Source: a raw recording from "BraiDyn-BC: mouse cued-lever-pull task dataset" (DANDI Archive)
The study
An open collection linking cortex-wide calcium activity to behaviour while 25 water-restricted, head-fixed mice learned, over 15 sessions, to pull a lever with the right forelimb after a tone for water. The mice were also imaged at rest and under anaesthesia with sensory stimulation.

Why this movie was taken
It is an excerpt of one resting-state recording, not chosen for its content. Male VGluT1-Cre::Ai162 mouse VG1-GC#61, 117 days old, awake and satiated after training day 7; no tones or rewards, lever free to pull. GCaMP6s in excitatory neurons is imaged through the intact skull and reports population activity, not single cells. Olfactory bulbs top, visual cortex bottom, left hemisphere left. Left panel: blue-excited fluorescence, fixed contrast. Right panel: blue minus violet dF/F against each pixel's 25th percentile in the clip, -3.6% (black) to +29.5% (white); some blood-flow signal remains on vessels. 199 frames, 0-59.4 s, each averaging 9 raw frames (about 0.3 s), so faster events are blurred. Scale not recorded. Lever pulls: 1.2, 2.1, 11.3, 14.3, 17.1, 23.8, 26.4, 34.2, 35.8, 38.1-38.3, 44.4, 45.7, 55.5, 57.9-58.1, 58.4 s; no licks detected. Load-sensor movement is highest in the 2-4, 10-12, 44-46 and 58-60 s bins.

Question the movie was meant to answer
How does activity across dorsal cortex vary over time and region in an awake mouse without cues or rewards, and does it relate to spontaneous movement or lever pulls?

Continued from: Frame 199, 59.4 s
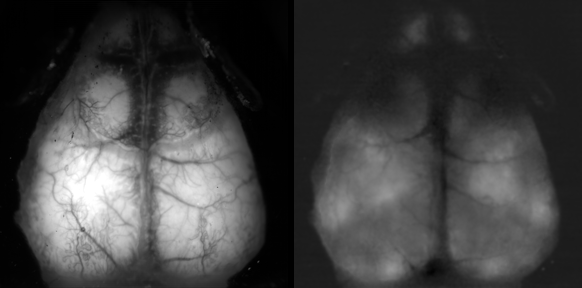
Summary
The dorsal cortex is a network of sensory, motor and association areas linked by callosal and thalamic connections. GCaMP6s reports the summed calcium entry that follows excitatory firing. Over a minute without cues or rewards, this cortex kept switching between three kinds of state. Low periods (9.9, 33.3, 53.1 s) were broken by brief bursts in visual and often frontal cortex, with central, probably limb somatosensory, areas low (6.3, 8.1, 22.8, 31.2, 42.9, 46.8, 50.1 s). Bursts rose within about 0.3-0.6 s and faded in place, probably as inhibition or synaptic depression stopped recurrent firing. Most were bilateral, but visual cortex also fired on one side alone (right at 10.2 s, left at 21.3 s). The widest activations, at 28.5 and 48.9 s, also involved lateral and central cortex. The third state followed most lever pulls: paired central foci rose to about 6-10%, reaching 13-15% at 58.8-59.1 s, when activity spread to lateral and posterior cortex. Sensory feedback and arousal probably drive it. The burst rises and falls are in the blue-excited fluorescence with little implied violet change, so they are mainly indicator signal. Blood flow or motion shows in the pull-locked sinus flashes and in the second after movement.

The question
The movie answers partly. Activity varies within a second and by region: visual bursts, anterolateral frontal activity (48.0 s), lateral activity (29.1 s) and limb-type activity (34.5, 58.5 s) are distinct patterns. The relation to movement depends on region. Central cortex rose to at least 6% with 12 of 15 pulls (not 26.4, 45.7 or 55.5 s), on average from 1.7% before to 6.5% at 0.3-0.6 s after, more than expected by chance, and it tracked load-sensor movement across two-second bins (rank correlation 0.69). These responses were not stronger on the left, as right-forelimb use alone predicts, so wider body movement is likely. Frontal cortex led some pulls (26.1, 38.1 s) but not others (34.2 s). Visual and frontal activity had no consistent relation to pulls or load: none of the nine largest visual bursts came within a second after a pull. Without face, eye or pupil measurements, and with one animal and few pulls, internal activity and unmeasured movement cannot be separated.

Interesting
1. Visual bursts are stereotyped but their leading hemisphere varies: left at 7.8, 42.6, 46.5 and 48.6 s, right at 49.8 s, equal at 30.9 s. Either side might ignite a shared recurrent circuit; alternatively, these are eye-movement responses, as saccades drive mouse visual cortex through retinal and pulvinar input (PMC9534749), or epileptiform events. Epileptiform events in other GCaMP6 lines were typically absent in visual cortex and nearly always symmetric (PMC5604087), which fits these bursts poorly but does not exclude them. Other resting recordings from this dataset also show large visual transients. Faster imaging with electrophysiology and eye tracking, then callosal silencing, would test this.

2. Central limb cortex stays relatively low during most visual bursts, while visual cortex is often low during limb responses, although both rise at 28.5, 48.9 and 59.4 s and their overall correlation is weakly positive. The opposition is therefore relative. Movement might gate thalamic drive or inhibition. Confidence is moderate. Longer recordings with full video, then recording or perturbing thalamus and inhibitory neurons, would test it.

3. The olfactory bulbs brighten about 0.6-0.9 s after pulls (12.0, 24.6, 39.0, 45.0 s) and are at their lowest as visual and frontal bursts begin; brightening as bursts fade (29.1, 51.0 s) is less consistent. Sniffing could link them to behavioural state, but blood flow is possible and confidence is low. Recording respiration, and imaging mice with a calcium-insensitive fluorescent protein, would separate these.

